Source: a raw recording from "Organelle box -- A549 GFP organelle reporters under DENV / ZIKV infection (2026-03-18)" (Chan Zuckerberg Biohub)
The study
Live A549 human lung adenocarcinoma cells, each well carrying one GFP-tagged organelle marker (MAP4, TOMM70, VPS35, ATG101, ATP1B3 or RAB11A), were imaged in 3D every 6 h on a spinning-disk confocal under dengue virus, Zika virus or uninfected conditions (two control wells). The collection allows organelle appearance to be compared across conditions over time.

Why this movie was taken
It is one of 9 fields from the dengue well (C5) with this marker; it was not chosen for what it shows and may be uneventful. Left: GFP-tagged ATP1B3, a plasma membrane marker, as a maximum projection that may not span the whole cell depth (gamma 0.7, fixed contrast, brightest parts can saturate). Right: label-free phase reconstructed from brightfield, one plane. No channel reports which cells are infected. Four frames, at 0, 6, 12 and 18 h after the first; filming began a few hours after virus was added, dose not given. 0.353 µm per pixel. Cells can move, divide or detach unseen between frames. Bleaching, drift and focus are uncorrected, and fields of one well may overlap.

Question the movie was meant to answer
In a well given dengue virus, do the ATP1B3-GFP signal and the cells' shape, number or position change over 18 h, and does any change differ from uninfected or Zika wells?

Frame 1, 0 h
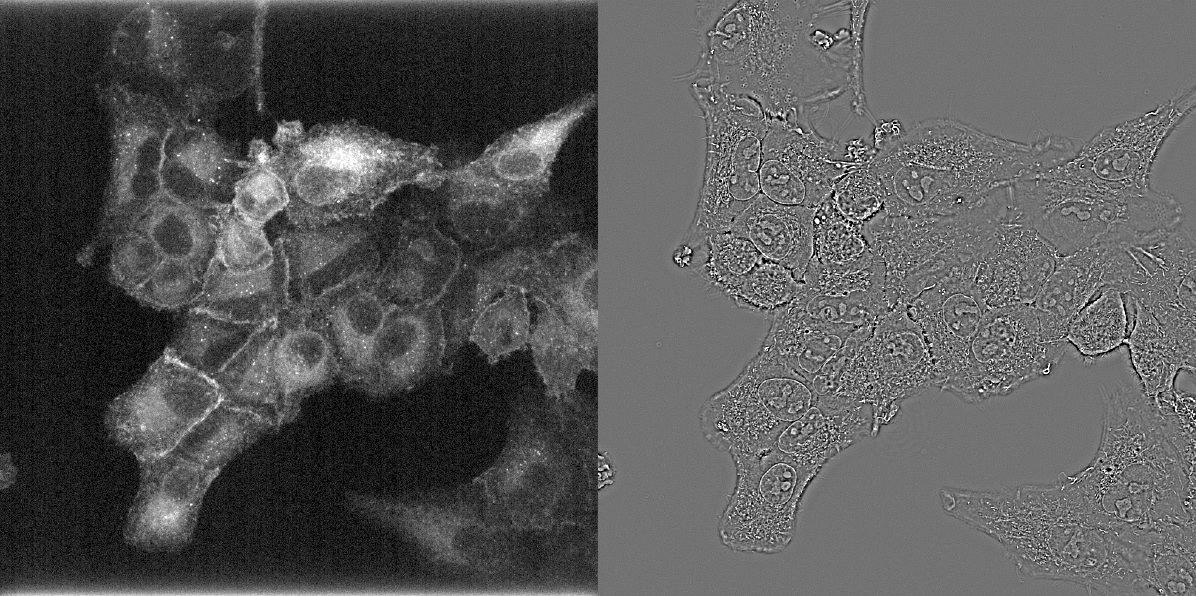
These A549 cells, a lung epithelial tumour line, are growing as a loosely joined island with bare substrate around it, and most look intact and well spread a few hours after dengue virus was added. ATP1B3 is the β3 subunit of the sodium-potassium pump. In other work, β subunits fold with the catalytic α subunit in the ER and escort it through the Golgi to the plasma membrane, where the pump maintains the ion gradients that control cell volume and membrane potential.

Here ATP1B3-GFP marks cell-cell contacts most sharply, where two apposed membranes seen edge-on add their signal. It also fills the cytoplasm around dark nuclei, rims some of them and forms scattered puncta, probably ER and Golgi pools plus transport or endocytic vesicles. Brightness varies between neighbours, which could reflect expression or cell thickness. Two compact, bright cells in the island's centre, granular in phase, are probably taller and less spread; small blebbed bodies beside them may be dying-cell remnants. Flat neighbours show clear nuclei and nucleoli.

Dengue replicates on remodelled ER, so infection could disturb pump synthesis, trafficking or cell survival. Nothing here identifies infected cells, and the rounding cannot be assigned to virus this early.

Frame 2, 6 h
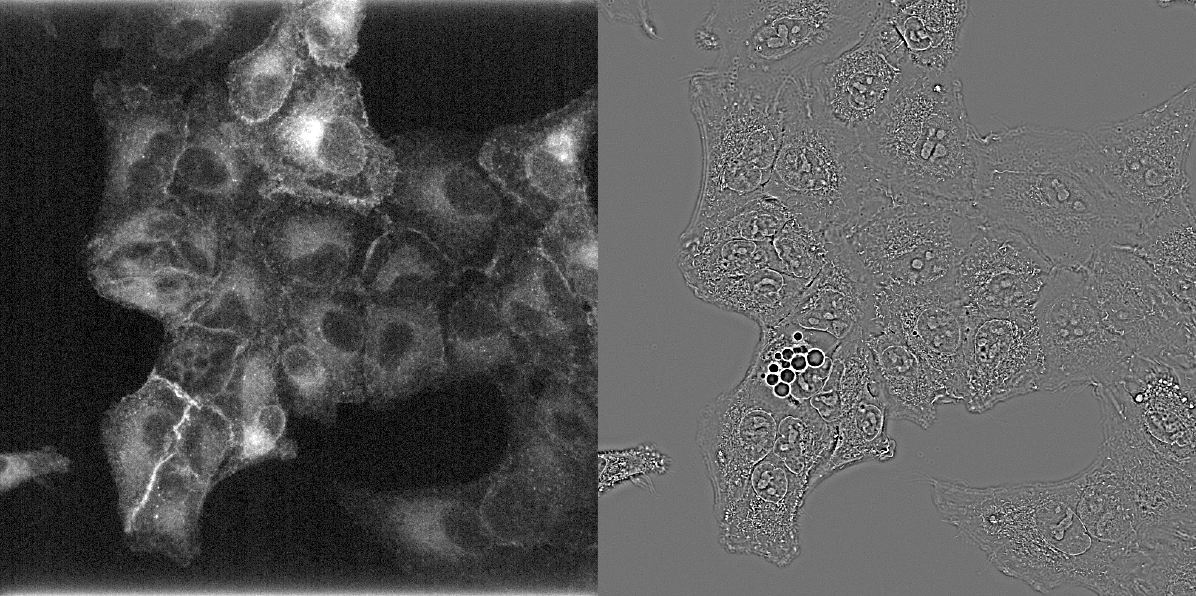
The island is rearranging without falling apart: over 6 h the cells have spread and shifted, covering about two thirds of the field instead of 57%, and those along the right have joined up around part of the former gap. Adherent A549 cells move this way without infection too. In the lower lobe, the cell that was already framed by a bright ATP1B3 contact at 0 h has extended along its neighbours. Its contact is still the brightest in the island, now somewhat longer and brighter, so this is probably the same junction stretched as the cells slid, with pump-bearing membranes stacked edge-on.

A large, strongly labelled cell has changed shape, and its internal ATP1B3 is now concentrated beside the nucleus while its edge stays labelled. That suggests a compact Golgi or recycling pool, or gathered ER, though cell thickness could contribute. The compact central pair is no longer in place. Two strongly labelled cells with sharp ATP1B3 edges now lie just beyond the large cell; they could be that pair, spread and moved, or newcomers.

One cell now carries a cluster of large, smooth spheres in phase, several micrometres across at most, where no cell had them at 0 h. ATP1B3 is excluded from them and outlines them, so they lie inside the cell, probably as vacuoles or lipid-rich bodies. Its neighbours look intact, so neither widespread death nor a dengue effect is evident.

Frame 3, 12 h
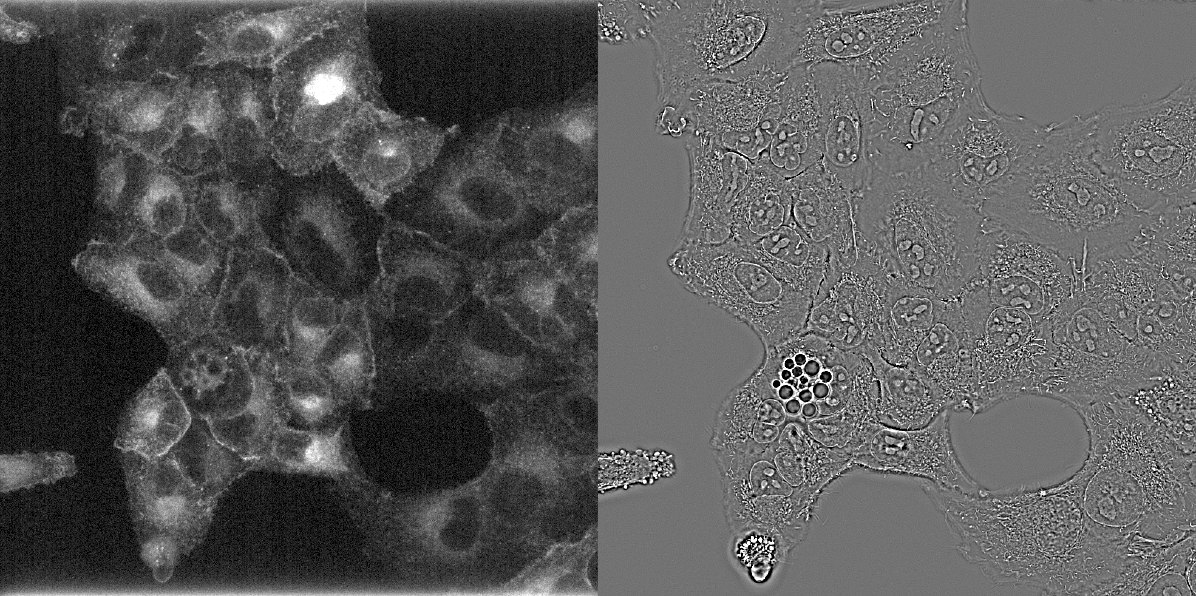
The island is closing its gaps while several cells concentrate ATP1B3 beside the nucleus. Cells from the lower lobe and the right side now meet in a thin bridge, enclosing bare substrate in a smooth-edged hole. Spreading and contractile edges could both produce that shape.

In the strongly labelled cell, the juxtanuclear pool has become compact and saturated, and smaller caps have appeared in several neighbours. Pump subunits may be accumulating in the Golgi or recycling compartment, or in ER crowded there. The ER reading has a precedent: Zika and dengue gather ER into large perinuclear replication compartments, which in Zika-infected HeLa cells rise from about 16 h after infection [PMC10754076]. Newly made ATP1B3 in that ER would be gathered with it, but nothing here marks virus, and thickness or focus could contribute. Many contacts remain labelled, so surface delivery has not clearly failed.

The bright lower contact has dimmed and shortened, and ATP1B3 now outlines a polygonal cell there, probably the same cell drawn back from its long shape. The large spheres persist as dark holes between labelled cytoplasm. In phase their interiors are dark where dense nucleoli are bright, which leans toward watery vacuoles rather than lipid, although a single plane leaves focus as a doubt. One compact, granular, blebbed body at the lower tip is probably a dying cell; most others remain spread.

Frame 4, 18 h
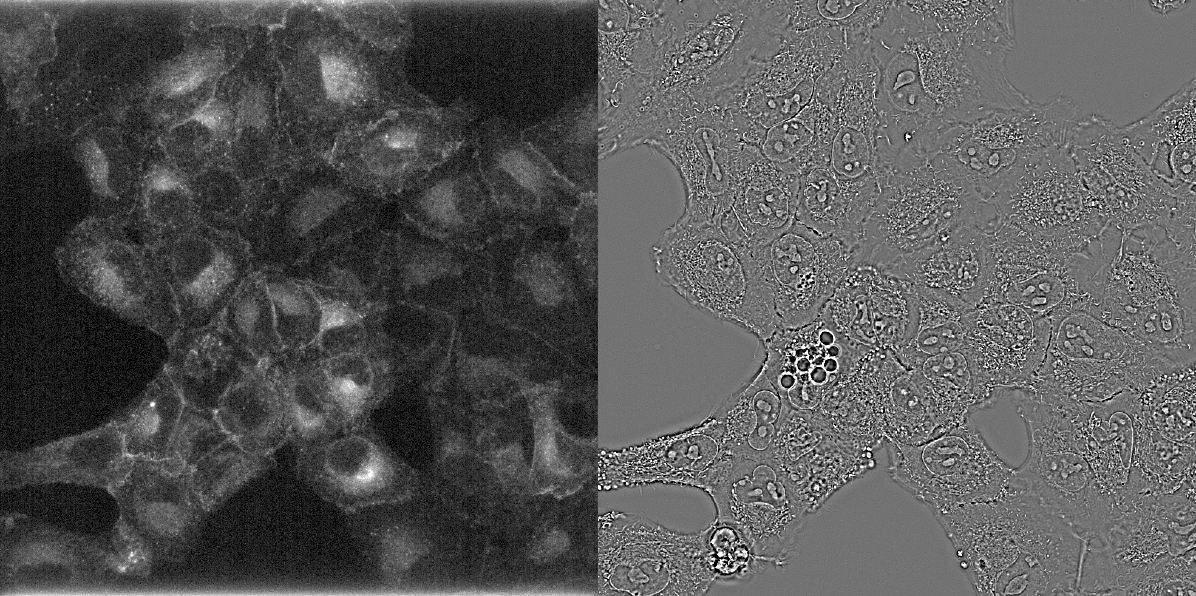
The epithelial island keeps closing its gaps and recruiting neighbours, so adhesion and motility remain active. The enclosed hole has shrunk to a narrow gap as cells spread into it, and the strongly labelled bridge cell now looks broader, with a clear nucleus and a crescent of ATP1B3 beside it. On the left, an elongated cell that previously showed only its granular tip has joined the lower lobe. ATP1B3 lines their new contact, so pump-bearing membrane is present at the fresh junction.

Juxtanuclear caps persist in many cells, several with a sharp boundary against the nucleus, while the ATP1B3 signal falls across the island. Averaged over cell-covered area it is about a quarter lower than at 12 h, and the lower-lobe contacts are fainter too. The formerly saturated pool, if I followed the same cell, has dimmed to roughly half and is less compact. The cells are probably holding less pump subunit overall, or spreading it more thinly, while keeping much of the remainder inside. Uninfected wells filmed the same way show no comparable fall at this step, which makes bleaching alone an unlikely cause.

The sphere-filled cell survives, with punctate ATP1B3 among its probable vacuoles, and the compact body at the lower tip remains. Most cells stay spread with clear nuclei, so no widespread cytopathic effect is evident by 18 h. Without an infection marker, no single cell's change can be assigned to dengue.

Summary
The sodium-potassium pump maintains the ion gradients that set A549 cell volume and membrane potential. In other work, its β subunits fold with the α subunit in the ER and pass through the Golgi to the plasma membrane [PMC8192048]. At 0 h, ATP1B3 marked contacts most sharply and also filled cytoplasmic pools and puncta. The cells then spread and joined neighbours, covering about 57% of the field at 0 h and 82% at 18 h. A lower-lobe contact that was bright at 0 h lengthened and brightened by 6 h, then dimmed as its cell drew back to a polygon by 12 h. At 12 h a cell bridge enclosed bare substrate, which narrowed to a small gap by 18 h. Over the same period ATP1B3 became concentrated beside the nucleus in many cells, while the overall signal fell. The brightest pool, saturated at 12 h, was much dimmer at 18 h, if I followed the same cell. One compact, probably dying body was present from 12 h. Most cells stayed spread with clear nuclei.

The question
ATP1B3 changes here in two ways: juxtanuclear caps are few at 0 h and common at 12 and 18 h, and mean signal over cell area falls by about 40% over 18 h. A second dengue field and one Zika field show the same pair of changes (signal down about 45% and 40%). Three uninfected fields from two wells do not: their signal changes by 0 to −15%, and perinuclear ATP1B3 is mostly a diffuse cloud or ring around the nucleus, although some cells have bright pools. Bleaching alone is therefore unlikely to explain the fall, assuming equal exposure. The dengue and Zika fields look alike, so nothing here is specific to dengue. Gap closing is not a virus effect, because uninfected fields fill in as much or more. More nuclei occupy the field by the end, but immigration and division cannot be separated, and widespread rounding or loss is absent. These are a few fields from single virus wells, with no infection marker and limited depth, so a well-to-well difference remains possible.

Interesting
1. Juxtanuclear ATP1B3 caps become common by 12–18 h in dengue and Zika fields. I favour ER gathered by replication: flaviviruses concentrate ER in perinuclear compartments, which in Zika-infected HeLa cells rise from about 16 h [PMC10754076]. Golgi or recycling cargo is the alternative. I am fairly sure of the redistribution and moderately inclined to this cause. Staining for NS3 or double-stranded RNA, with GM130 and calnexin, in dengue and control wells would test it.

2. ATP1B3 signal falls while the caps persist. Reduced synthesis, retention and degradation in the ER, or removal from the surface could each do this, and I cannot choose. Surface biotinylation and total ATP1B3 blots over time, beside infected-cell staining, would separate them.

3. One cell gains large spheres between 0 and 6 h and holds them to 18 h, with ATP1B3 around dark holes. Their dark phase interiors favour watery vacuoles over lipid, moderately; a membrane coat of ATP1B3 is uncertain. LAMP1, a neutral-lipid dye and dextran uptake would separate the options.

